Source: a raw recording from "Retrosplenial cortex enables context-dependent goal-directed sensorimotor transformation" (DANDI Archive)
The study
Thirsty head-fixed mice learn to lick for water within 1 s of a brief single-whisker deflection, rewarded only under one of two background noises alternating every 20 trials; licking after a tone is always rewarded. It asks how context changes cortical activity flow from sensation to movement.

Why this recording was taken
It is one of many widefield sessions, not selected for its content. Awake female mouse PB190 (C57BL/6 listed; exact line inferred) has jRGECO1a in left dorsal cortex, imaged through the skull: brighter means more population calcium, but blood volume also alters brightness. One dF/F panel, -2.7% (black) to +10.6% (white), baseline each pixel's 25th percentile; no haemodynamic, motion or bleaching correction. 200 frames, 0.15 s each (15 averaged), 0-29.85 s; 27.8 µm pixels, enlarged 2x. Anterior right, lateral up, midline bottom; top right is outside the brain and may flicker. Brown noise (whisker rewarded). Whisker deflections 2.9, 11.0, 28.9 s; first licks ~3.3, 11.4, 29.3 s, with water; no-stimulus trial 19.8 s, no lick response. Other movements are unlisted. Approximate atlas positions (x from left, y from top, %): whisker S1 (36,42), S2 (34,26); auditory (26,18); tongue/jaw S1 (61,41), M1 (74,52); anterolateral motor (80,66); whisker M1/M2 (70,81); retrosplenial (43,90).

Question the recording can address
Does brightness change around whisker deflections, licking and the no-stimulus trial, and where and when?

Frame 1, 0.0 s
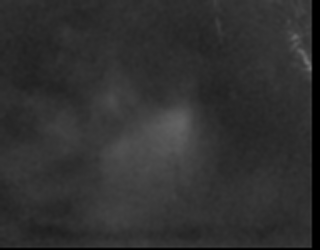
The left dorsal cortex of an awake, thirsty mouse is being filmed through the skull, with sensory, motor and association areas in view together. jRGECO1a reports calcium entering active neurons, so each pixel pools many cell bodies and their surrounding neuropil. Whisker input normally travels through brainstem and thalamus to whisker S1 and S2, which connect with whisker motor cortex; tongue and jaw motor areas, including anterolateral motor cortex, help plan and drive licking. Here brown noise signals that a whisker deflection earns water, so the recording can ask where activity appears after each deflection, how it relates to licking, and what happens in a trial without a stimulus.

Nearly 3 s before the first deflection, most of the cortex sits near its low baseline, including the anterior and medial motor areas. The activity is not uniform, though: a modest patch, roughly 2% above baseline, lies between whisker S1 and tongue/jaw S1 and slightly medial to them, trailing back toward medial parietal cortex, with a fainter focus near whisker S1. Its position suggests limb somatosensory cortex, so it may reflect paw or postural movement, or spontaneous activity; because blood volume is uncorrected, a vascular contribution remains possible. One frame cannot separate these.

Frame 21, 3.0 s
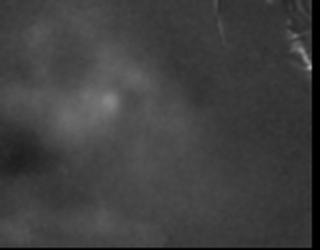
Whisker S1 now appears to be responding to the first deflection. Its cortex was dim at 2.5 s, but at 3.0 s, about 0.1 s after the deflection and before the first lick at ~3.3 s, a compact focus there reaches roughly 4%, about 2 points above the cortex around it. That timing and place fit thalamic input driving local neurons. A weaker band reaches anterolaterally toward the S2 side, and a diffuse rise extends behind whisker S1, while tongue/jaw M1 and anterolateral motor cortex show no matching focus.

The response lands on restless ongoing activity. The early limb-area patch was gone by 0.3 s. Probable visual cortex brightened to about 3% by 1.2 s; posteromedial cortex then fell to the display floor at 1.35 s and flared near retrosplenial cortex at 1.5 s, and visual cortex itself reached the floor by 1.8 s. Reversals within 0.15 s suggest synchronized firing and silence, perhaps tied to arousal, more than blood volume. Cortex beside the whisker site also brightened before touch, to 2–3% at 1.35 s and faintly to its anterolateral side at 2.7 s, so one trial makes the sensory reading likely, not certain.

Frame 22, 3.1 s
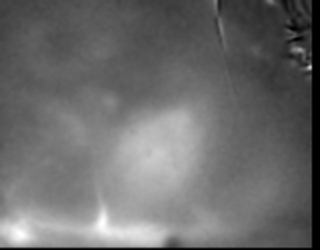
Within 0.15 s, activity spreads from a local whisker response to much of dorsal cortex, just before or around the first lick (~3.3 s). The strongest broad rise, to roughly 7%, fills cortex anteromedial to whisker S1, probably limb sensorimotor cortex, and its anterolateral edge reaches toward tongue/jaw S1. Whisker S1 keeps a small focus, but it barely stands out because its surroundings have brightened. Medial frontal cortex, including near whisker M1/M2, rises more modestly; tongue/jaw M1 and anterolateral motor cortex share the general rise without a distinct focus.

Limb engagement suggests the mouse is bracing or moving its paws as it prepares to lick, with body feedback and motor commands mixed together; this is a guess, as no movement is shown. The sharp, branching brightness along the midline looks vascular, and tissue motion or blood volume probably contributes, so it is weak evidence for retrosplenial firing. Motion could also inflate the widespread rise.

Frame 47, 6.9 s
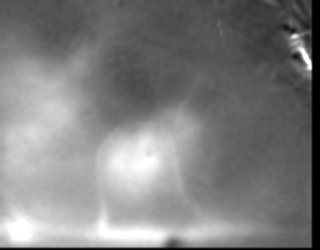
Limb cortex keeps firing through the rewarded lick, orofacial cortex joins it, and posterior cortex follows, while whisker S1 loses its focus. From 3.45 s, just after the first lick, a patch lateral to tongue/jaw S1 reaches about 5%, where tongue contact and jaw movement while drinking could excite neurons; it is still visible at 5.25 s and fades by 5.7 s, perhaps as licking wanes. Tongue/jaw M1 and anterolateral motor cortex show no distinct focus.

The probable forelimb end reaches nearly 9% at 4.05 s and halves by 4.8 s. The area then surges again from 4.95 s and exceeds the display ceiling between 5.4 and 5.9 s, and its core later shifts posteromedially, toward probable hindlimb cortex. That second surge comes well after the whisker deflection, so postural or paw movement is likelier than a delayed sensory response. The midline flares at its start, a sign of motion, but dims as the patch peaks, which argues against one shared artefact; vessel outlines at 6.3–6.9 s show that blood volume or motion still contributes.

Posterior, probably visual, cortex brightens abruptly by 6.3 s and then broadens, perhaps with arousal. Whisker S1 falls below 1% by 4.3 s, so its response was brief; it later shares the general rise, to 3–4%, without a focus.

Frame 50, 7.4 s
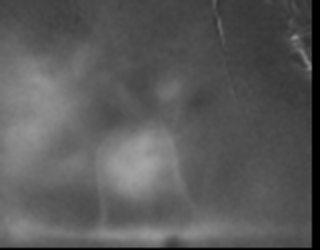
The broad activity that followed the reward is collapsing, with limb cortex and posterior cortex outlasting the areas around them. Probable hindlimb cortex falls from near the display ceiling to about 5–6% but keeps its place, as expected if a movement-related burst is ending while indicator-bound calcium clears. Probable visual cortex fades too, and medial parietal and retrosplenial cortex darken most clearly by 7.4 s. This shared decline may reflect falling arousal or the end of a movement.

The midline and the base of its branching vessel stay intense at 7.0 s, then lose nearly half their brightness by 7.2 s and most of it by 7.4 s. So abrupt a fall along vessels suggests tissue settling after motion more than neurons falling silent or a slow blood-volume change, and some of the wider dimming may share that cause.

By 7.4 s a small focus, near 3%, emerges between whisker S1 and tongue/jaw S1, possibly in the snout or lip representation. With no stimulus delivered, self-generated facial movement or touch is plausible, but it is faint and brief so far.

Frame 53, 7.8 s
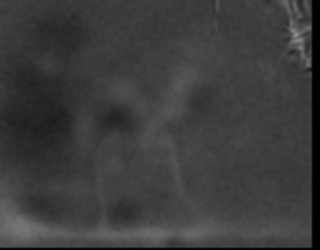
Limb and visual cortex stop firing as a sustained group, and dorsal cortex returns to a quiet state. Probable hindlimb cortex falls from about 5% to under 1% in 0.45 s, roughly as expected if population firing largely ceases and calcium clears from jRGECO1a. Its anterolateral edge, toward probable forelimb cortex, fades last.

Probable visual cortex fades gradually, then drops from about 2% to nearly 1% below baseline in the last 0.15 s. Clearance alone should not carry it below its quiet level, so coordinated suppression of local firing is plausible, as at 2.0 s, though blood volume or motion may deepen the dip.

The possible snout or lip focus persists but weakens and stretches into a narrow band toward limb cortex, so some somatosensory activity outlasts the collapse. Cortex just medial to whisker S1 and near tongue/jaw S1 stays dark beside it. Anterior motor areas show no new focus, giving no sign of renewed lick-related activity.

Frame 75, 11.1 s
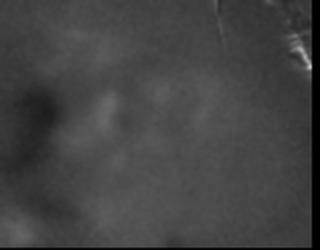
Whisker S1 probably responds to the second deflection: about 0.1 s after it and before the first lick at ~11.4 s, a narrow focus approaching 3% stands where cortex was slightly below baseline at 10.8–10.95 s. It lies at the same spot as the first response but rises only about 1 point above its surroundings, so it looks weaker, with a tail reaching posteriorly. Another faint patch lies toward auditory cortex and S2. Faint foci also came near whisker S1 without a stimulus, as at 8.4 s, so the match in place and timing matters more than the brightness. Anterior and medial cortex has also risen about 1%, with no clear tongue/jaw M1 or anterolateral focus.

Before this, probable visual cortex flickered between silence and partial recovery. It reached the display floor at 7.95 s, recovered at 8.1 s, and fell repeatedly until about 9.0 s, with the 8.4 s dip taking in posteromedial cortex. It stayed near 2% from 9.6 to 10.65 s and is dim again now. Such rapid, sharply bordered changes suggest repeated synchronized pauses, perhaps at low arousal, more than blood volume. A weak hindlimb patch at 9.75 s and foci near tongue/jaw S1 at about 9.0 and 10.65 s may reflect unlisted paw or orofacial movements.

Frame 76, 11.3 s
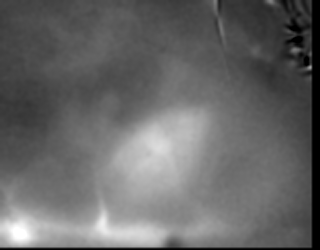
Within 0.15 s, the second deflection's small whisker S1 response gives way to a surge in probable limb sensorimotor cortex, just before or around the first lick (~11.4 s). The limb area climbs from about 1% to 7–8%, with a crisp lateral border and an anterolateral arm reaching the edge of tongue/jaw S1. Whisker S1 keeps only a faint focus near 2%, so the sensory response is again brief.

The first trial followed the same order, which makes a link to the stimulus-to-lick sequence likelier than a chance spontaneous burst. Probably the mouse tenses or moves its paws as it starts to lick, engaging motor commands and body feedback together. Anterior and medial frontal cortex rise diffusely to about 3%, without a distinct tongue/jaw M1 or anterolateral focus, while probable visual cortex remains comparatively quiet.

The midline and its vessel flare again; movement or blood volume probably contributes, so retrosplenial firing remains uncertain.

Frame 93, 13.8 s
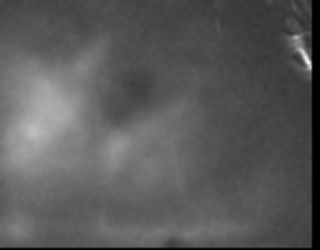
Limb cortex leads, orofacial cortex joins, and posterior cortex follows after the rewarded lick, repeating the first trial's order. The limb surge touches the display ceiling at 11.4 s, as the first lick comes. From 11.55 to 12.6 s a separate patch just lateral to tongue/jaw S1 is active near 4%, probably reflecting tongue and jaw sensation during drinking; it is nearly gone by 13.3 s. Whisker S1 sinks to about baseline by 12.15 s, so the deflection leaves no sustained response there.

Limb activity contracts posteromedially toward probable hindlimb cortex, which fluctuates between about 6 and 8% until 13.05 s; the area then weakens to about 3%, leaving a small posterior remnant. Continued postural or paw movement is plausible. The midline has already faded by 12.9 s, so a single shared artefact does not explain this activity.

Probable visual cortex jumps to 6–7% between 12.9 and 13.3 s and stays active as limb cortex declines, with an arm reaching toward auditory cortex. This comes about 2 s after the first lick, so an arousal or movement-state change is likelier than a direct whisker response.

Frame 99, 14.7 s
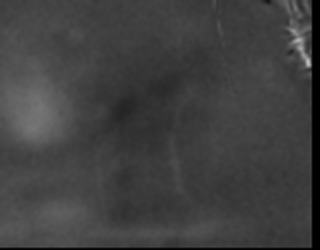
Dorsal cortex settles toward quiet about 3 s after the second rewarded lick, and limb cortex drops out before visual cortex. The small remnant in probable hindlimb cortex has largely gone by 14.3 s, so the limb surge is over, as expected if the mouse has stopped shifting its posture or paws.

Probable visual cortex loses its arm toward auditory cortex by about the same time, then shrinks to a compact patch near 3%, roughly half its earlier level. This gradual decline over 0.9 s fits firing that tapers while calcium clears from jRGECO1a. Unlike at 7.8 s, no abrupt drop below baseline follows so far.

Whisker S1 sits slightly below baseline, and a dim band now runs from it anterolaterally toward tongue/jaw S1. Reduced local firing is plausible, but vessel outlines sharpen by 14.7 s, so blood volume or motion may contribute. Tongue/jaw M1 and anterolateral motor cortex show no distinct focus.

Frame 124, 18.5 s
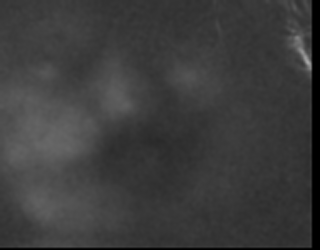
Between rewards the cortex runs on self-generated activity, and whisker S1 now brightens with no deflection listed. Its focus reaches about 2% at 18.5 s, close in brightness to the second response, so brightness alone cannot identify touch; but it lies slightly anterior and stands out less from its surroundings. A small focus at the touch site itself, at 16.8 s, stands out about as much as the second response. Spontaneous firing or self-initiated whisking is plausible. Other foci had reached 2–3% near whisker S1 and tongue/jaw S1 by 15.9 s and return in shifting positions from 17.2 s, perhaps with facial movements, while limb cortex is faintly active at 16.5 s as lateral somatosensory cortex dims.

Probable visual cortex did drop abruptly after all: it dips below baseline by 15.3 s and reaches the display floor at 15.6–15.75 s, when posteromedial cortex falls with it. It partly recovers within 0.15 s while a dark patch persists at its anterior edge, then climbs to 3–4% by 17.9 s before easing. This repeats the earlier pause-and-rebound without a listed stimulus, favouring a fluctuating arousal or network state, though blood volume may contribute. Anterior motor areas stay mostly quiet, so the no-stimulus trial approaches against an active sensory background.

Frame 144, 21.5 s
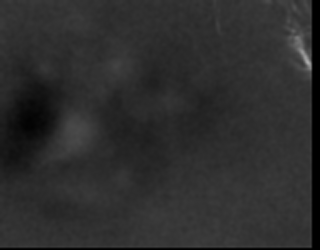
Without a touch, the cortex does not launch the limb surge that followed both deflections within about 0.3 s. Around the no-stimulus trial at 19.8 s, limb and medial frontal cortex stay at or below baseline, the midline does not flare, and tongue/jaw M1 and anterolateral motor cortex form no focus. This fits the absence of licking and ties the earlier surges more closely to touch and licking, though it is one trial.

Somatosensory cortex still fires by itself: the focus in whisker S1 fades by 18.9 s, and weak foci of 1–2% recur at shifting places near it, including one just anterior at 20.1 and 20.4 s.

Probable visual cortex falls from about 2% at 19.35 s to near the display floor by 19.65 s, before the trial begins, so the trial did not start the pause. It then flickers, nearly recovering at 19.95 and 20.25 s and reaching the floor again at 20.1 and 20.4–20.6 s, with posteromedial cortex sharing several dips. It climbs toward baseline by 21.0 s, then dips posterolaterally by 21.5 s while adjacent cortex brightens. Reversals within 0.15 s favour repeated synchronized silence over blood volume, which usually changes more slowly.

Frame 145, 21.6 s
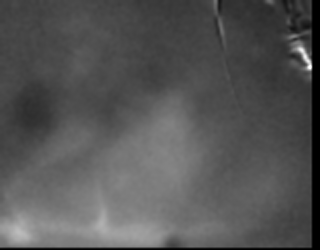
Limb sensorimotor cortex surges without a deflection or listed lick, probably because the mouse starts moving spontaneously. In 0.15 s it climbs from slightly below baseline to about 4%, and the active area runs from the medial edge of tongue/jaw S1 back toward medial parietal cortex. Medial frontal cortex rises to about 2%. Whisker S1 forms no focus and stays darker than the limb area, so touch is an unlikely trigger. Tongue/jaw M1 and anterolateral motor cortex also show no distinct focus.

This weakens my earlier link between the limb surge and touch and licking: the surge more probably accompanies body movement, which task licking may include. The midline and its branching vessel flare again, and a lateral vessel shows paired bright and dark edges, a sign of tissue shift that may inflate the widespread rise.

The silent posterolateral patch, probably visual cortex, rises from the display floor to near baseline, as if movement or arousal ended the pause, although the shared brightening could lift it too.

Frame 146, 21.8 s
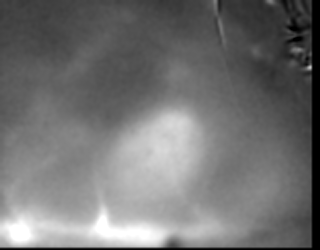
Limb sensorimotor cortex reaches full surge strength with no whisker deflection listed. In another 0.15 s its population calcium doubles from about 4% to 8%, matching the first moments of the bursts after both deflections, so neither touch nor a rewarded trial is needed to produce one. The active region gains a crisp lateral border and reaches anterolaterally, probably through forelimb cortex, to the edge of tongue/jaw S1. Such an area-specific edge suggests local firing, probably motor commands mixed with paw and body feedback, on top of any global artefact.

Whisker S1 shares only the general rise, to about 2%, without a focus. A faint patch appears lateral to tongue/jaw S1, where activity followed drinking earlier, so facial movement may be joining in. Frontal cortex climbs diffusely to about 4% near and medial to anterolateral motor cortex. The posterolateral, probably visual, pause has ended, reaching 3–4%.

The midline and its vessel now exceed the display ceiling, so motion or blood volume probably inflates the wider rise.

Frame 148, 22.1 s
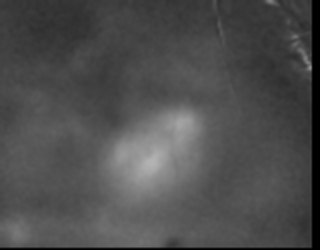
Limb sensorimotor cortex stays active while the brightening it shared with the rest of dorsal cortex drains away within 0.3 s. Medial frontal cortex falls from about 4% to under 2%, and the midline drops from above the display ceiling to 2–3%, losing its vessel flare. So fast a loss along vessels favours tissue settling after motion, with brief widespread firing possibly contributing. Limb cortex still reaches 6–7% and keeps most of its lead over its surroundings, so local firing is the likelier source there; part of the 8% at 21.8 s was probably the shared rise.

The limb area now resolves into separate foci. At 21.9 s the anterolateral, probably forelimb, end is brightest; now a posteromedial site, probably hindlimb, leads, perhaps as movement passes between limbs or posture shifts. A dark vessel line contributes to the split. Whisker S1 returns near baseline, and the faint patch lateral to tongue/jaw S1 disappears, leaving little support for sustained facial movement.

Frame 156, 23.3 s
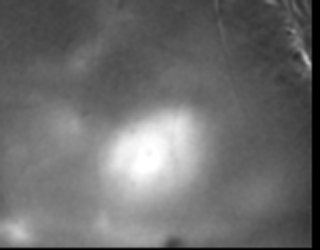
Limb sensorimotor cortex ends one burst and launches a stronger one, again with no deflection or listed lick, probably as a second bout of spontaneous movement begins. The limb area falls to about 2–3% by 22.6 s, its probable forelimb end dropping out before the hindlimb core, while retrosplenial cortex dips below baseline. The limb area then climbs through 5% and 8% to exceed the display ceiling at 23.3 s, with the forelimb end rejoining. Its scale suggests many neurons firing together, probably combining motor commands with paw and body feedback.

At 22.8 s the lateral vessel shows paired edges and the midline flares, so tissue motion marks the restart. The midline rises only from about 3 to 5% while limb cortex doubles, so local firing better explains most of the later rise.

A patch lateral to tongue/jaw S1 appears at 22.65 s, reaches about 3% by 22.95 s and then blurs into the general rise. It occupies the site active after rewarded licks, so facial movement or unlisted licking may accompany the body movement. Probable visual cortex and a spot near auditory cortex and S2 brighten modestly, perhaps with arousal. Medial frontal cortex shows a faint patch, but whisker S1 and tongue/jaw M1 form no focus.

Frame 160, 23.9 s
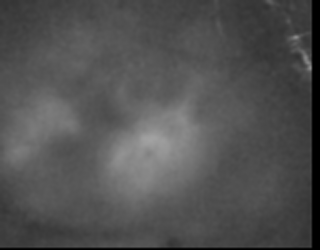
Limb sensorimotor cortex is weakening after its second spontaneous burst, while probable visual cortex stays active. The limb area falls from above the display ceiling to about 8% by 23.6 s and 4–5% by 23.9 s, most steeply between 23.4 and 23.7 s. That pace fits firing that drops sharply while calcium clears from jRGECO1a, perhaps because the movement is pausing; remaining activity means the burst may not be over. Its forelimb end and hindlimb core fade together, unlike the previous burst, with a weak arm still reaching tongue/jaw S1.

Probable visual cortex holds at 3–4%, as it did during the burst, and extends posteriorly as its surroundings dim. So far it outlasts limb activity; it has not surged afterwards as it did following both rewards, so the match to that order is only partial. A brief patch toward auditory cortex at 23.6 s also fades.

The posterior midline focus lasts through 23.7 s, then vanishes within 0.15 s as nearby retrosplenial cortex darkens; motion or blood volume may contribute. Whisker S1 still forms no focus.

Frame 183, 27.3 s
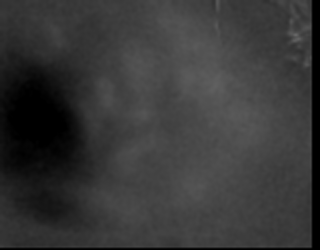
Probable visual cortex goes from strong activity to an abrupt pause after the limb bursts end. Before that, probable hindlimb cortex rebounds from 4–5% to about 8% by 24.6 s with only a small midline rise, which favours local firing and perhaps renewed movement, then fades to about 2% by 26.1 s.

As limb cortex quiets, visual cortex builds to about 6% at 26.25 s, contracts to a compact patch near 4% at 26.7 s, drops below baseline at 27.0 s and reaches the display floor by 27.3 s. Clearance alone cannot explain the undershoot, so coordinated silencing is plausible, perhaps as movement and arousal subside; blood volume may deepen it. A shallower dip posteromedially suggests neighbouring cortex is partly recruited.

Foci shift near whisker S1 and lateral to tongue/jaw S1 without a listed stimulus or lick. The orofacial site reaches about 3% at 25.65 s and nearly 4% at 27.0 s, not far below its level after rewarded licks, so facial movement, unlisted licking or spontaneous firing can also engage it.

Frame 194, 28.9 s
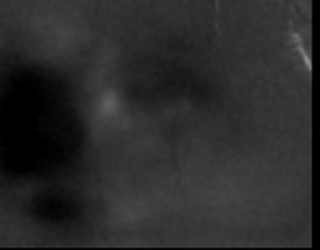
Whisker S1 probably responds to the third deflection, within about 0.1 s and before the first lick at ~29.3 s. A compact focus near 2% stands at the same spot as the first two responses. It is dimmer than the first but rises almost as far, nearly 2 points, above its surroundings. Ongoing activity could contribute: somatosensory, orofacial and visual cortex flashed together at 28.5 s, before the touch, with about 3.5% just medial to the whisker site and about 4% lateral to tongue/jaw S1, with no lick listed. A streak remained medial to the whisker site at 28.65 s. Limb cortex and the midline have not surged, and tongue/jaw M1 and anterolateral motor cortex form no focus.

Cortex lateral to tongue/jaw S1 now falls below baseline. In trained mice a whisker stimulus can briefly suppress orofacial cortex (PMC8285666), but this dip is already present at 28.8 s and had no counterpart after the first two deflections.

Probable visual cortex has meanwhile gone from pause to rebound to pause in under 2 s. Activity returns at its posterior edge by 27.9 s and shifts anteriorly by 28.4 s; darkness then follows from the same edge, reaching the display floor by 28.9 s. That order suggests a travelling wave of firing and silence, perhaps a low-arousal rhythm. Because the dimming began before the deflection, touch did not start it.

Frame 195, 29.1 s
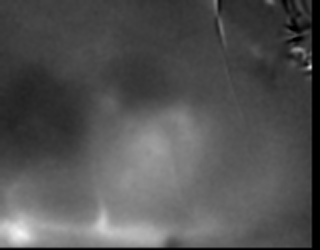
Limb sensorimotor cortex surges just before the first lick (~29.3 s), the third time it has followed a deflection within about 0.3 s. In 0.15 s it climbs from about baseline to 5%, with an anterolateral arm reaching the edge of tongue/jaw S1, while whisker S1 keeps only a faint focus. Three matching sequences, and none in the no-stimulus trial, support a link to touch and lick preparation. The spontaneous bursts after 21 s suggest the shared element is body movement, perhaps the mouse tensing its paws to lick.

Medial frontal cortex rises diffusely to 2–3%; tongue/jaw M1 and anterolateral motor cortex again form no distinct focus.

Probable visual cortex lifts from the display floor to just below baseline but stays darker than its neighbours, so the pause may persist beneath a shared brightening. The midline flare and the lateral vessel's paired edges point to tissue motion, which probably inflates that wider rise and leaves retrosplenial firing uncertain.

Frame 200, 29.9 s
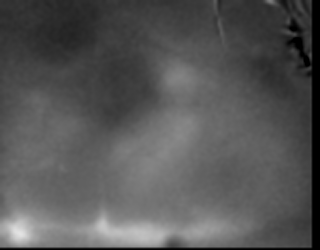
Orofacial cortex joins limb activity as licking begins, repeating the order after the first two deflections. Limb sensorimotor cortex peaks near 9% at 29.3 s, strongest at its probable forelimb end, then falls to about 4% by 29.9 s. A separate patch lateral to tongue/jaw S1 appears at 29.4 s, just after the first lick (~29.3 s), and holds near 4%, probably reflecting tongue and jaw contact during drinking. The same site flashed as brightly at 28.5 s without a listed lick, but only for one frame, so persistence fits drinking better than brightness does. The midline stays bright as limb cortex falls, so a shared artefact does not explain the limb decline.

Whisker S1 loses its focus and nears baseline. Medial frontal cortex and the anterolateral motor region rise diffusely to 3–4% and ease, still without a distinct tongue/jaw M1 focus. Probable visual cortex recovers to about 2% as the pause ends, while cortex near the auditory area dims.

Across three deflections, a brief whisker S1 focus at one site precedes a limb surge and then orofacial activity; the surge is absent in the no-stimulus trial, but similar spontaneous bursts point to movement as its likely driver.

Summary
Dorsal cortex combines touch input, movement commands, body feedback and internal state, and jRGECO1a reports their pooled calcium. After deflections at 2.9, 11.0 and 28.9 s, one small site in whisker S1 brightened within about 0.1 s, to roughly 4, 3 and 2%. Limb sensorimotor cortex then surged, just before or around the first lick (3.1, 11.3, 29.1 s). Cortex lateral to tongue/jaw S1 joined about when licking began, probably with drinking (about 3.5–5.3, 11.6–12.6, 29.4–29.9 s). After the first two rewards, probable visual cortex brightened 2–3 s after the first lick.

Between trials, activity generated itself. Foci appeared near whisker S1 without touch (18.5, 28.5 s), and probable visual cortex repeatedly fell silent and recovered (about 1.8, 8–9, 15.7, 19.7–20.7, 27.3 and 28.9 s). The limb surge was absent around the no-stimulus trial, but two bursts without a listed stimulus began at 21.6 and 22.8 s, the second exceeding the display ceiling at 23.3 s. Unlisted movement probably drove them. Midline and vessel flares often accompanied surges, so motion or blood volume contributes.

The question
Partly. Brightness changes around every deflection and lick: whisker S1 first (3.0, 11.1, 28.9 s), limb cortex and diffuse frontal cortex about 0.15 s later (3.1, 11.3, 29.1 s), then the orofacial patch. The no-stimulus trial at 19.8 s has no limb surge or midline flare; a visual pause was already under way by 19.65 s, so the trial did not start it.

The sequence repeats, but its causes remain unclear. The whisker responses are no brighter than some spontaneous foci, yet they recur at one site and are among the sharpest local rises there; a spontaneous focus at 16.8 s matches the second. In another session of this mouse, three unlicked deflections each gave a weak whisker focus, but only one was followed by a limb surge, about 0.5 s later; another mouse surged after a deflection without a lick response. So the surge need not follow touch or require licking. The orofacial site also reached about 4% at 28.5 s without a listed lick. Tongue/jaw M1 and anterolateral motor cortex never form a distinct focus. With only brown noise, context effects cannot be judged.

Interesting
1. Probable visual cortex flickers between silence and recovery within 0.15–0.3 s, often with posteromedial cortex, and near 28 s the change seems to travel. Bouts near 5 Hz shared by visual and retrosplenial cortex occur spontaneously in awake mice (PMC12894671), and could be blurred here by 0.15 s averaging. I am confident of the pauses and fairly confident they are neural, since one tdTomato session showed no such drops; the rhythm is a guess. Unaveraged frames, pupil tracking and silicon probes would test it.

2. Limb cortex far exceeds the whisker response and surges as readily without a listed stimulus as after one; bursts reach the display ceiling in both cases (5.4–5.9, 11.4, 23.3 s), so the largest cannot be ranked. Body movement may therefore dominate signals in this task. The tdTomato session showed vessel and midline changes but no sharp limb surge, favouring local firing. I am confident of the spontaneous bursts, moderately of movement. Paw video and paw EMG, with movement regressed from many trials, would test it.

3. Posterior activity follows limb activity after both early rewards (6.3, 13.3 s) and outlasts the spontaneous bursts, peaking at 26.25 s. Movement could raise arousal and so visual-cortex excitability, or drive it through motor feedback. Confidence is low to moderate, from few episodes. Burst-aligned averages with pupil data, then silencing limb motor cortex or neuromodulatory input, could separate these.

